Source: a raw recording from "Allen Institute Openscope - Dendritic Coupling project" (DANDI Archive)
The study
The authors image awake, head-fixed mice, free to run on a wheel, at two depths of visual cortex at once. They ask whether coupling between distal apical dendrites and cell bodies of pyramidal neurons depends on how well visual input matches predictions. Mice were habituated to Gabor-patch sequences and natural movies whose patterns were violated in later sessions.

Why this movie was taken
It is one excerpt of many recordings, not chosen for its content. Female mouse 621603 (Rbp4-Cre;Camk2a-tTA;Ai93, 172 days) expresses GCaMP6f in layer 5 pyramidal neurons of the lateromedial visual area; brightening reports calcium rises with activity. Left: nominal depth 35 µm, aimed at apical dendrites. Right: 355 µm, aimed at cell bodies. Bright cells may ghost at the same spot in the other panel. Gabor sequences run throughout (four 0.3 s images, 0.3 s blank, every 1.5 s); surprise sequences fall at 7.9-10.6 s and 25.9-31.6 s. Recorded running speed is 0 throughout. The clip lasts 44.41 s (160 frames, about 0.28 s each, three raw frames averaged from 10.7 Hz), so faster changes are blurred. Motion-corrected and denoised by the authors; contrast fixed separately per panel, gamma 0.7. Scale not recorded; the picture may be rotated or mirrored.

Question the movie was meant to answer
How does activity in each plane vary over time, and does it differ between regular and surprise sequences or relate across planes?

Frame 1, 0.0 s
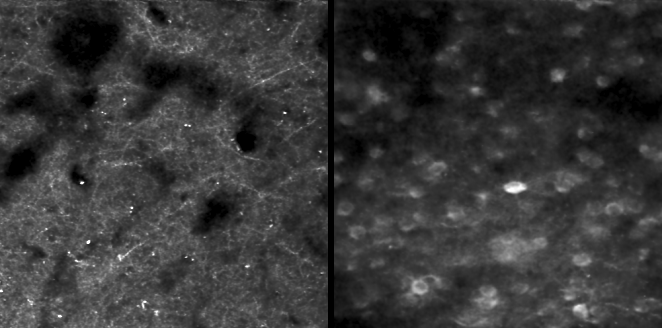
Layer 5 pyramidal neurons span the cortical depth: basal inputs arrive near the soma, while a long apical dendrite carries a tuft into layer 1, where feedback axons from other areas terminate. In other work, tuft input can trigger dendritic calcium spikes that promote somatic bursting, and back-propagating action potentials can carry calcium signals upward. The experiment therefore asks whether regular and prediction-violating Gabor sequences engage the two compartments together or separately.

In the superficial plane, thin GCaMP6f-filled processes form a dense mesh consistent with tuft branches, interrupted by unlabelled gaps that are probably blood vessels. The scattered compact bright spots could be spines, boutons, dendrites cut end-on or autofluorescent granules; only their behaviour over time can separate these.

In the deep plane, many somata appear as rings because GCaMP is largely excluded from healthy nuclei. Most are dim, as expected for sparsely firing neurons, though expression level and focus also set brightness. One flattened soma in the close-up is far brighter and filled throughout: it may be strongly active, or it may be a calcium-loaded, overexpressing cell with indicator in its nucleus. The animal is stationary and a regular sequence is running, so this frame gives a baseline but no evidence yet of responses or coupling.

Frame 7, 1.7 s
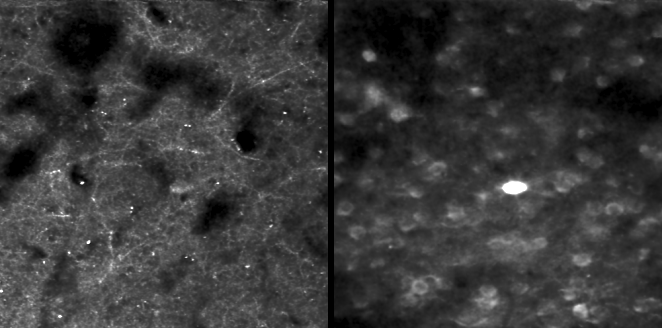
Several layer 5 neurons and superficial dendrites become active at about the same time, during regular sequences with the animal still. The very bright soma dips slightly until 0.8 s, is rising by 1.4 s and saturates by 1.7 s, while two hazy somata emerge from background over the same frames. Such fast rises probably reflect spike bursts. The bright cell can therefore still respond, which weakens the idea that it is simply calcium-loaded. Other somata, including a large ring-shaped one, dim gradually, as expected while calcium is cleared and the indicator unbinds after earlier spiking.

In the superficial plane, a group of branches near the lower edge is lit at the start and fades within about 0.6 s. A diffuse deep glow and a soma farther up fade along with it, so both planes may be recovering from a shared event just before the clip. Different short stretches, scattered over much of the tuft plane, light from 1.4 s, suggesting transients in other tuft branches. Many compact spots stay constant, favouring autofluorescence or calcium-independent signal. The new superficial blob directly matching the bright soma's position is probably its ghost. The shared timing could reflect common drive, but does not show that these branches and somata belong to the same cells.

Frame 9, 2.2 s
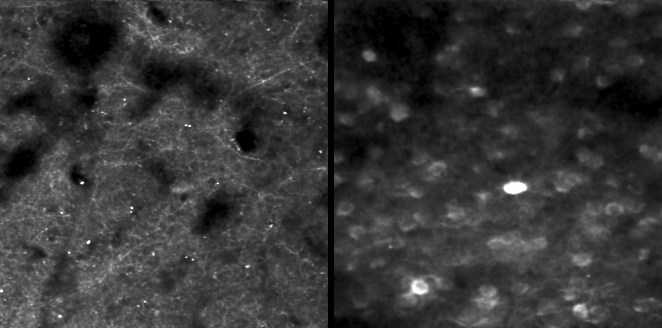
Another layer 5 neuron now fires, probably in a brief burst, while recently active tuft branches recover. The ring-shaped soma near the lower edge of the deep plane is dim through 2.0 s, then brightens sharply by 2.2 s. Its centre stays darker than its rim, as expected for indicator mostly kept out of the nucleus, and the ring touching it barely changes, so this looks like one cell's response rather than tissue movement or a general rise. A compact soma in the upper deep plane also starts to climb by 2.2 s, and the two hazy somata begin to fade. The very bright soma stays largely saturated, which hides most of any decay or further spiking.

In the superficial plane, several short segments lit at 1.7 s are largely gone by 2.2 s, fitting calcium clearance and GCaMP6f's fast decay, while other straight processes persist. No clear new branch transient accompanies the ring soma's rise. That does not show uncoupling, because its tuft may lie outside this thin plane. The blob matching the bright soma persists with it, supporting a ghost. Regular sequences continue, so surprise cannot explain this activity.

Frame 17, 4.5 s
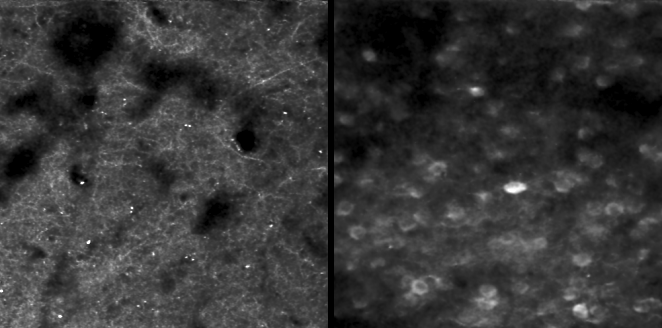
Two layer 5 neurons peak and then recover in turn. The ring-shaped soma near the lower edge reaches its peak at 2.5 s, falls steeply by 3.1 s, then declines more slowly until it is close to its neighbours by 4.5 s. GCaMP6f decays within a few hundred milliseconds after single spikes in other work, so this longer tail probably reflects a burst, perhaps with a few trailing spikes, followed by calcium extrusion and buffering. The compact soma in the upper deep plane climbs over about half a second to a peak near 2.8 s and loses only about half its rise by 4.2 s, which suggests repeated spiking. A fine neurite beside it becomes visible as it peaks. The very bright soma leaves saturation gradually but stays filled and bright, consistent with strong expression, a high resting signal or continued firing.

The superficial blob matching that soma fades as well, which again fits a ghost. Most tuft processes hold steady, apart from a short beaded segment that flashes at 3.9-4.2 s with no clear somatic partner. Regular sequences repeat every 1.5 s, yet none of these somata clearly fires again, so these bursts do not recur with every sequence.

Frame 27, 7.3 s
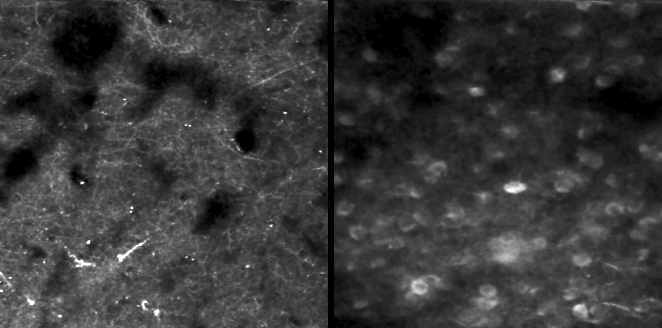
Several layer 5 neurons and a group of tuft branches become active together after a mostly quiet spell, still before the first surprise sequence. A process near the tuft plane's upper edge had flashed alone at 5.9 s. From 7.0 to 7.3 s, separate branch segments brighten strongly in one region of the superficial plane while most of the mesh stays unchanged. They may be parts of one tuft crossing the thin focal plane, since in primary visual cortex most layer 5 tuft events are shared across a cell's branches (PMC6974354), though synchronous tufts of several cells are also possible.

In the deep plane, a diffuse glow, probably an active cell out of focus, starts rising by 6.7-7.0 s, and fine neurites light near it. The ring-shaped soma that fired at 2.2 s also brightens, more weakly than before, and a soma farther up joins only at 7.3 s.

The same branches, the glow and the upper soma were all lit together in the first frame, so this grouping has now occurred twice. The ring cell is a weaker candidate parent because its larger burst at 2.5 s came without these branches. Repetition favours a real link with the glow or upper soma, but it cannot yet say which cell owns the tuft or which compartment led.

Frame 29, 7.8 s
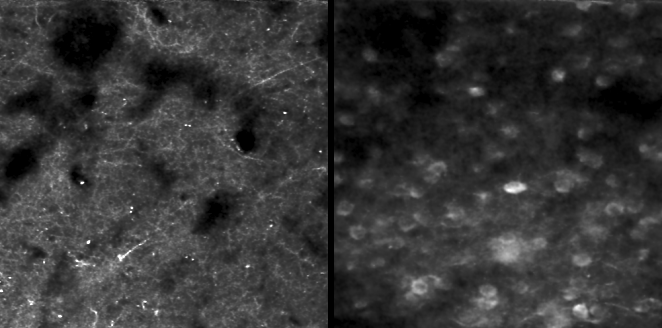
The group of tuft branches is recovering together, while the deep cells that were active with them also decline. The branches stay near saturation through 7.5 s, then all lose much of their GCaMP6f signal by 7.8 s. This shared rise and fall strengthens the idea of a common event, either one tuft or synchronously driven tufts, rather than independent local synaptic inputs. The jagged segments fade further than the straight one, perhaps because thinner branches clear calcium faster, though saturation hides their true peaks.

The ring-shaped soma is already dimming by 7.5 s, whereas the soma farther up and the diffuse glow peak with the branches at 7.5 s. The upper soma then halves by 7.8 s, while the glow loses only about a fifth, suggesting slower calcium clearance or continuing activity out of focus. Matching peaks keep these two as the better candidate partners, but decay times cannot settle it.

Different curved superficial processes light near the lower edge at 7.8 s, and a faint deep glow appears near that edge in the same frame. The surprise sequence begins only at 7.9 s, so it did not trigger the branch group and is unlikely to have triggered this pair.

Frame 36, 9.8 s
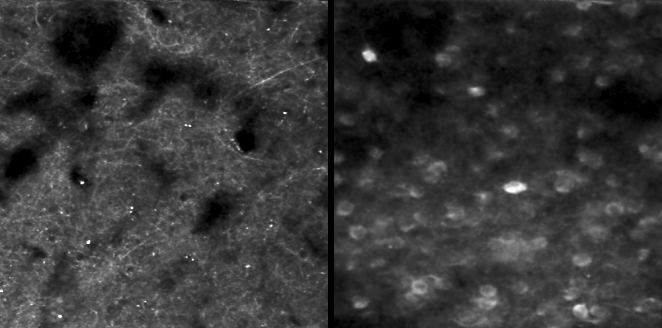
Individual layer 5 neurons become active one after another during the surprise sequences, and one tuft process fires with the first of them. A ring-shaped soma brightens by 8.4 s, peaks near 8.7 s and has lost about three quarters of its rise by 9.5 s, as expected for a short burst. A smaller soma nearer the very bright cell rises and falls with it. In the same frame a curved process at the upper edge of the tuft plane saturates, then clears by 9.2 s. This process barely changed before, so it is a candidate partner for either soma, though a single shared event cannot link them.

A compact soma instead climbs from about 8.9 s to saturation at 9.5 s and is only slightly dimmer at 9.8 s; this build-up probably reflects spikes accumulating calcium faster than it is cleared. Another soma near the lower edge emerges by 9.5 s. Neither has a visible tuft event, as often happens when somatic signals weaken on the way to the tuft (PMC6974354) or the tuft lies out of plane.

The branches active earlier keep fading as calcium is removed.

Because bursts also occurred before 7.9 s, and these are staggered and few, they could be surprise-driven, ordinary Gabor responses or spontaneous.

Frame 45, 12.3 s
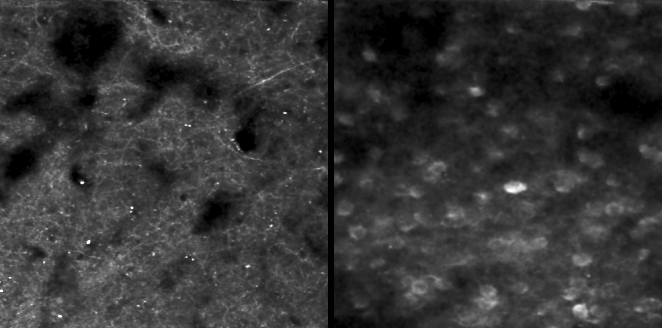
A long straight tuft process has a brief calcium event while most recently active somata recover. It lies well away from the branches that fired at 7.3 s, beyond a round vessel gap, and had shown no event of its own until now. It starts to brighten at about 10.1 s, peaks along much of its visible length at 10.6 s and is almost back to its earlier level by 11.2 s. That extent suggests a branch-wide dendritic spike or back-propagating burst rather than input to one spine. A process near the upper edge and a short stretch farther along also flash at 10.3-10.6 s, so they may belong to the same tuft or share its input.

The compact soma that saturated at 9.5 s is falling as the branch lights: it drops steeply between 10.1 and 11.2 s, then slowly, as its calcium is cleared. A small soma flashes near 10.1 s, another at the deep plane's lateral edge peaks near 11.2 s and fades by 11.5 s, and a hazy one rises modestly by 12.0 s. None peaks with the branch.

The branch event falls at the end of the surprise period, but one occurrence cannot establish a surprise response.

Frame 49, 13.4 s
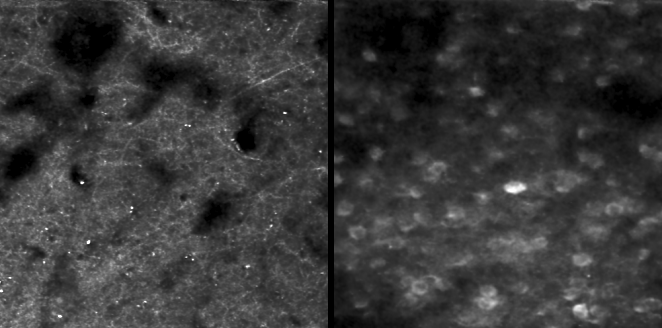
The layer 5 network is mostly quiet in this stretch of regular sequences, with one modest somatic response. A small soma toward the lateral edge of the deep plane is barely distinguishable at 12.8 s, brightens by 13.1 s and is clearer still at 13.4 s, while most neighbours hold steady. It is the soma that flashed near 10.1 s. A rise in one cell alone fits a few spikes in that neuron better than tissue movement or shared drive. A thin neurite also becomes faintly visible from 12.8 s, but it cannot be traced to that soma.

The compact soma that saturated during the surprise period dims slightly further, in the slow tail of its calcium clearance. The very bright soma stays filled without a new jump, consistent with a high resting signal.

The tuft plane shows no strong branch event. Two compact processes from the 7.3 s group do brighten weakly at 12.8-13.1 s, and the diffuse deep glow that accompanied that group rises a little with them. This small echo is consistent with the earlier grouping but too faint to prove it. The long straight process remains faintly visible, so part of its signal is probably baseline indicator. One small somatic response after surprise ends is too little evidence to compare conditions.

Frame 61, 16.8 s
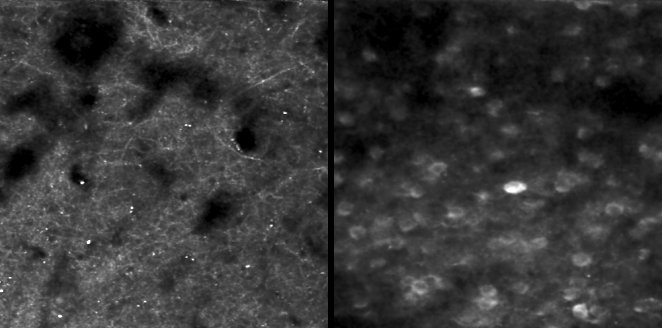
Layer 5 neurons fire in small groups and then one after another during regular sequences, while the tuft plane shows no strong branch event. Three well-separated somata brighten together by 14.0 s. Two have lost most of their rise by 14.5 s, whereas the hazier one, which also fired at 1.7 s, fades over about a second, suggesting more spikes or slower calcium clearance. The soma near the lower edge that fired at 9.5 s then lights from 14.5 s and peaks near 14.8 s. A flattened soma beside the very bright one shows a small rise by 15.1 s, peaks near 15.9 s and is almost gone by 16.8 s.

The very bright soma brightens modestly at 16.2-16.5 s, probably through renewed spiking, as its neighbour is already fading; spilled light therefore does not explain the pair. A short superficial stretch and a couple of thin processes also brighten briefly at about 16.5 s, too small to assign to a cell.

These staggered bursts resemble those at 8-10 s, so such sparse somatic activity is not unique to surprise. The quiet tuft plane again suggests that somatic bursts can occur without visible dendritic events, though the parent tufts may lie elsewhere.

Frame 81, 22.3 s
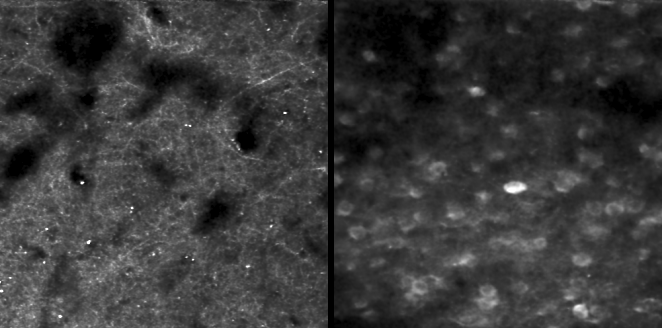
Layer 5 neurons keep firing, mostly in turn, during regular sequences, each recovering on its own. The small soma that responded at 13.4 s brightens to 17.6 s, partly recovers by 18.2 s, then rises higher at 18.7-19.0 s, with a smaller bump near 19.8 s before fading by 20.4 s. Repeated separate bursts explain this better than one continuous plateau. Two somata nearer the lower edge flash together at 17.9 s and are nearly gone by 18.4 s. One of them, an elongated soma above the ring cells, fires again at 22.3 s. The flattened soma beside the very bright one peaks at 19.6 s and is down by 20.1 s, fitting another short burst in the cell active near 15.9 s. The compact soma in the upper deep plane rises near 20.4 s, the very bright soma near 21.2 s, and a soma below it near 21.8 s.

In the tuft plane, only one spot along the long straight process brightens at 19.6-19.8 s, which fits a local input better than a branch-wide event. There is no group event like that at 7.3 s. These responses precede the second surprise period, adding to a baseline of sparse firing against which it must be judged.

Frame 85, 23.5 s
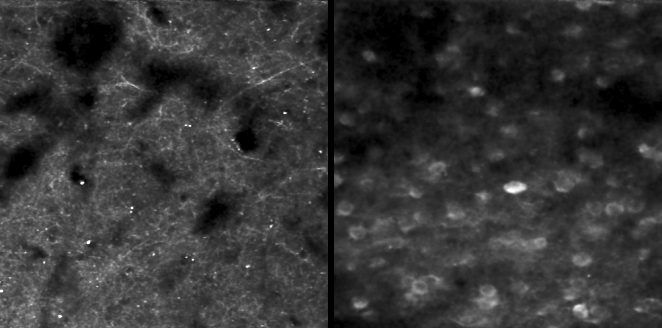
Several layer 5 neurons fire within about half a second during regular sequences, and several tuft branches join the last of them. The elongated soma active at 22.3 s fades by 22.9 s as its calcium is cleared. A soma near the lower edge is bright at 22.6-22.9 s and has lost most of its rise by 23.2-23.5 s. Two well-separated somata, one near the deep plane's lateral edge, rise together by 23.2 s and are dimmer at 23.5 s, as expected for brief bursts; they may share an input, but one coincidence could be chance. At 23.5 s a different soma, directly beside the lower-edge one, lights in its turn. It is the cell that fired at 9.5 and 14.8 s.

In the tuft plane, a short straight process and a few scattered thin segments light at 23.5 s, one frame after the paired somata but in the same frame as this last soma. It is therefore the better candidate partner. However, its two earlier bursts came without these segments, so the match could be chance or could reflect a stronger burst that reached the tuft. Averaging blurs the order. Surprise has not yet resumed.

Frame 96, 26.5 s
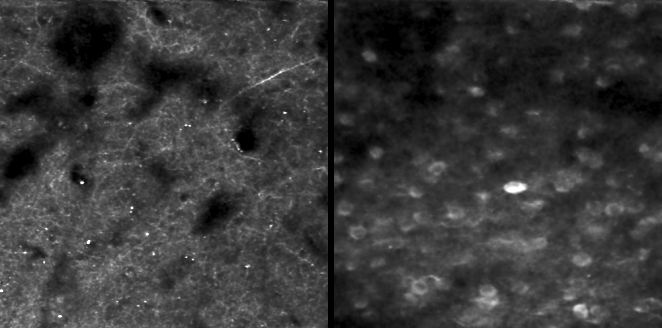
A superficial dendrite and at least two layer 5 somata become active just after the second surprise period begins at 25.9 s. The long straight process, weakly lit at 26.0 s, brightens along much of its length by 26.5 s, again suggesting a branch-wide calcium event. The small soma that fired repeatedly at 17.6-19.8 s emerges one frame earlier, at 26.3 s, and the flattened soma beside the very bright cell rises by 26.5 s. That flattened soma's bursts near 15.9 and 19.6 s came without a branch-wide event, so a pairing is not supported.

The very bright soma is not reacting to surprise: it climbs from 25.1 s and is saturated by 25.4 s, probably through renewed spiking.

Before this, at 24.0 s, jagged branches beside the long straight process brighten briefly, and the straight process itself rises modestly near 24.3 s. They follow the scattered segments lit at 23.5-23.7 s, so tuft activity was already present during regular sequences. Earlier responders recover: the paired somata and short straight branch dim by 24.0-24.6 s, and the lower-edge soma fades mainly between 23.7 and 24.3 s.

The straight process also lit during the first surprise period, but two occasions cannot exclude spontaneous activity.

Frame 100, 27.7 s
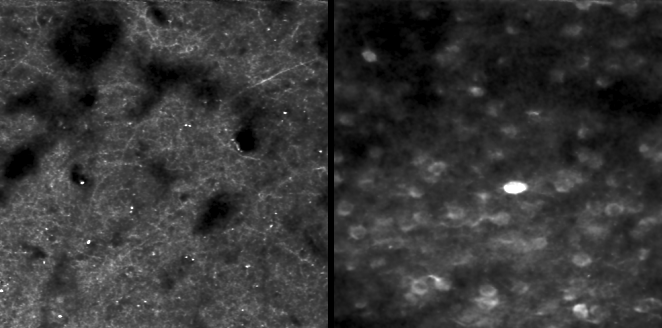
A new pair of layer 5 neurons fires as the branch and somata active at 26.5 s recover. Two somata, one beside the ring-shaped cell near the lower edge and one below the very bright soma, change little through 27.4 s and then rise by 27.7 s. A wavy neurite running up to the second brightens with it, so it is probably that cell's own dendrite, filled by back-propagating spikes. The very bright soma, slightly below saturation until 27.1 s, climbs again by 27.4-27.7 s, and a compact soma far from it builds up from 27.1 s.

The straight tuft process stays bright through 26.8 s and then falls over about half a second. The soma that emerged with it has already faded by 26.8 s, and the flattened one dims by 27.1 s. This order could reflect a longer dendritic calcium event or different cells. No tuft event clearly accompanies the new somatic rises, and similar bursts before surprise leave its effect unproven.

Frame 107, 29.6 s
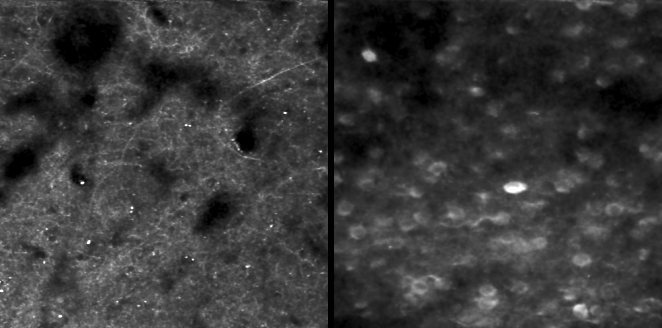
One layer 5 neuron now fires twice about 1.4 s apart, close to the 1.5 s sequence period. The soma below the very bright cell and its wavy neurite peak together at 27.9 s, dim by 28.5 s, then brighten again together at 29.3 s. This repeated joint rise strengthens the idea that the neurite is that cell's own dendrite. The spacing could mean stimulus locking, but two events cannot exclude chance.

The other recent responder, beside the ring cell near the lower edge, also peaks at 27.9 s but fades by 28.5 s without firing again. Two other somata, one in the cluster below the very bright cell and one far from it, flash at 29.0 s and then decline, as expected for brief bursts. The very bright soma slowly leaves saturation, suggesting calcium clearance after its renewed firing.

No clear branch-wide event appears in the tuft plane, so these somatic responses during surprise have no visible dendritic partner there.

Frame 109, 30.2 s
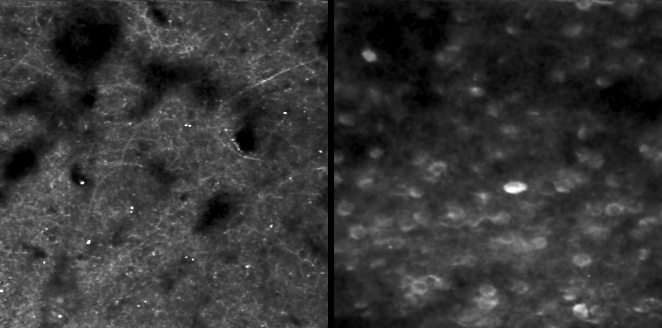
The layer 5 soma below the very bright cell fires once more and then clears its calcium. After dipping at 29.6 s it rises slightly again at 29.9 s, as does the stretch of wavy neurite nearest it, and both fall clearly by 30.2 s. The shared bump and decline further support the neurite being that cell's own dendrite. The small rise probably reflects a few extra spikes about 0.6 s after the larger burst. That spacing does not match the 1.5 s sequence period, so it weakens, without excluding, the idea that the cell is locked to the sequences.

Only one modest new response appears: a small soma away from the bright cell is faint through 29.9 s, then stands out by 30.2 s while most neighbours hold steady or fade, suggesting a few spikes in that neuron. The very bright soma stays filled with no new jump, and the distant compact soma is declining after its slow build-up.

The tuft plane shows no clear branch event, and the long straight process remains at about its resting signal. Continuing surprise therefore does not, at this moment, produce widespread activation in either plane.

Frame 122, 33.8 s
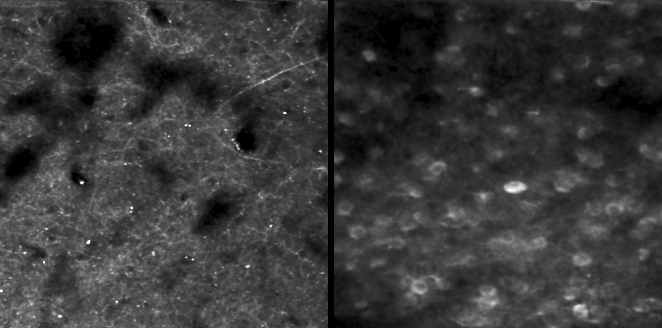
Tuft branches fire in two separate events, one late in the surprise period and one just after it, while somatic firing stays sparse. The long straight dendrite is near rest at 30.7 s, strongly lit along its length at 31.3-31.6 s, and largely recovered by 32.1 s, again fitting a branch-wide spike or back-propagating burst. A short beaded segment nearby lights briefly too. This branch has now fired in both surprise periods, but three events cannot establish a preference.

From 32.1 to 32.4 s, after surprise has ended at 31.6 s, at least eight separate short segments scattered across most of the tuft plane flash together and are nearly gone by 33.0 s. Their shared timing suggests one widely spreading tuft, or several tufts driven together. No soma in the deep plane clearly rises with them, so the parent probably lies outside it.

The elongated soma above the lower-edge ring cells flashes at 31.3 s and is gone by 31.8 s. Its earlier bursts at 17.9 and 22.3 s came without the straight branch, so it is a weak candidate partner. The soma with the wavy neurite does not fire near 30.7 s, which weakens the sequence-locking idea. A ring-shaped soma and a short neurite brighten at 33.2 s. The very bright and distant compact somata dim, consistent with calcium clearance.

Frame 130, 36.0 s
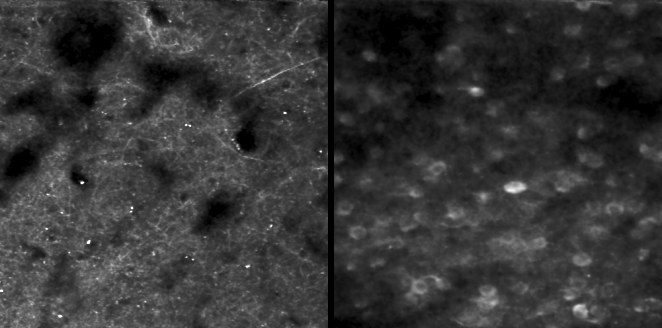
A small group of tuft branches fires briefly during regular sequences, about 3 s after surprise ended. Jagged segments beside the long straight process are at or near rest at 34.1 s, lit strongly at 34.4-34.6 s and much reduced by 34.9 s, suggesting a short dendritic spike or back-propagating burst. They are the branches that flickered at 24.0 s. The straight process shows only a small rise, so it either belongs to another tuft or takes little part.

In another region, two compact processes of the 7.3 s group also light at 34.1-34.4 s, most strongly one of them. The diffuse deep glow and fine neurites that accompanied that group rise with them, repeating the pattern more weakly. This strengthens the link between those processes and the glow, although the group's jagged and straight branches barely respond.

A hazy soma and the flattened one beside the very bright cell also peak at 34.4 s, so the jagged branches have several possible partners. A compact soma in the upper deep plane rises modestly from 34.4 s and stays raised through 36.0 s, probably through repeated spiking.

A flattened cell beside the lower-edge ring cell flashes at 35.2-35.5 s without a branch event. A process near the tuft plane's upper edge brightens by 35.8 s. Surprise is clearly not required for strong tuft activity.

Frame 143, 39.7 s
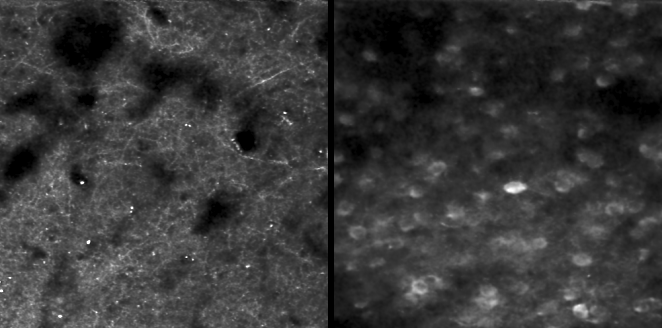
The long straight tuft dendrite fires twice more during regular sequences, about 5 and 7 s after surprise ended, while the somata stay mostly quiet. It peaks along much of its length at 36.3 s and has largely recovered by 37.1 s, fitting another branch-wide spike or back-propagating burst. A second, smaller event peaks at 38.8 s, mainly along its middle stretch. Events outside surprise weaken the suggestion that the branch prefers it. No soma clearly rises with either, so its parent probably lies outside the deep plane, or the events were dendritic. A soma in the upper deep plane flashes at 37.4 s and a hazy one at 37.7 s, after the first branch event is over.

The process near the upper edge of the tuft plane flickers, dipping at 36.3 s, brightest near 36.9 s and mostly recovered by 38.0 s, suggesting repeated activity. The compact soma in the upper deep plane dims gradually as calcium is removed. Another short superficial stretch flashes with the straight process at 38.8 s.

At 39.7 s, a short jagged tuft segment lights, and a process beside a probable vessel brightens along more of its length. The lower-edge ring cell rises modestly in the same frame, but this single coincidence cannot link them.

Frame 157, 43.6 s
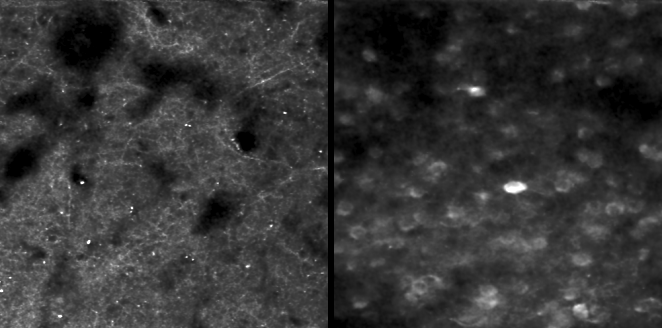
The layer 5 network becomes active again about 10 s after surprise ended, with different tuft branches and somata responding in quick succession. At 41.6 s the compact soma in the upper deep plane brightens sharply together with its thin neurite, dims by 43.0 s and rises again by 43.6 s, suggesting two bursts and supporting the neurite as its own dendrite. The jagged branches that lit at 34.4-34.6 s stay dark, so they are unlikely to be this soma's. Instead, scattered tuft segments across the plane light with it, including one at the lateral edge, and most fade by 42.2 s.

At 42.2 s curved branches at the tuft plane's lower edge peak, after a clear rise at 41.9 s, and are well below half by 43.0 s. The very bright soma saturates at 42.2 s, and a diffuse glow near the deep plane's lower edge jumps then and outlasts the branches. The same branches and glow appeared together at 7.8 s, and neither has clearly fired without the other. They are plausible parts of one cell, with the branches slightly ahead here, but two coincidences cannot prove it. Strong activity in both planes clearly does not require surprise.

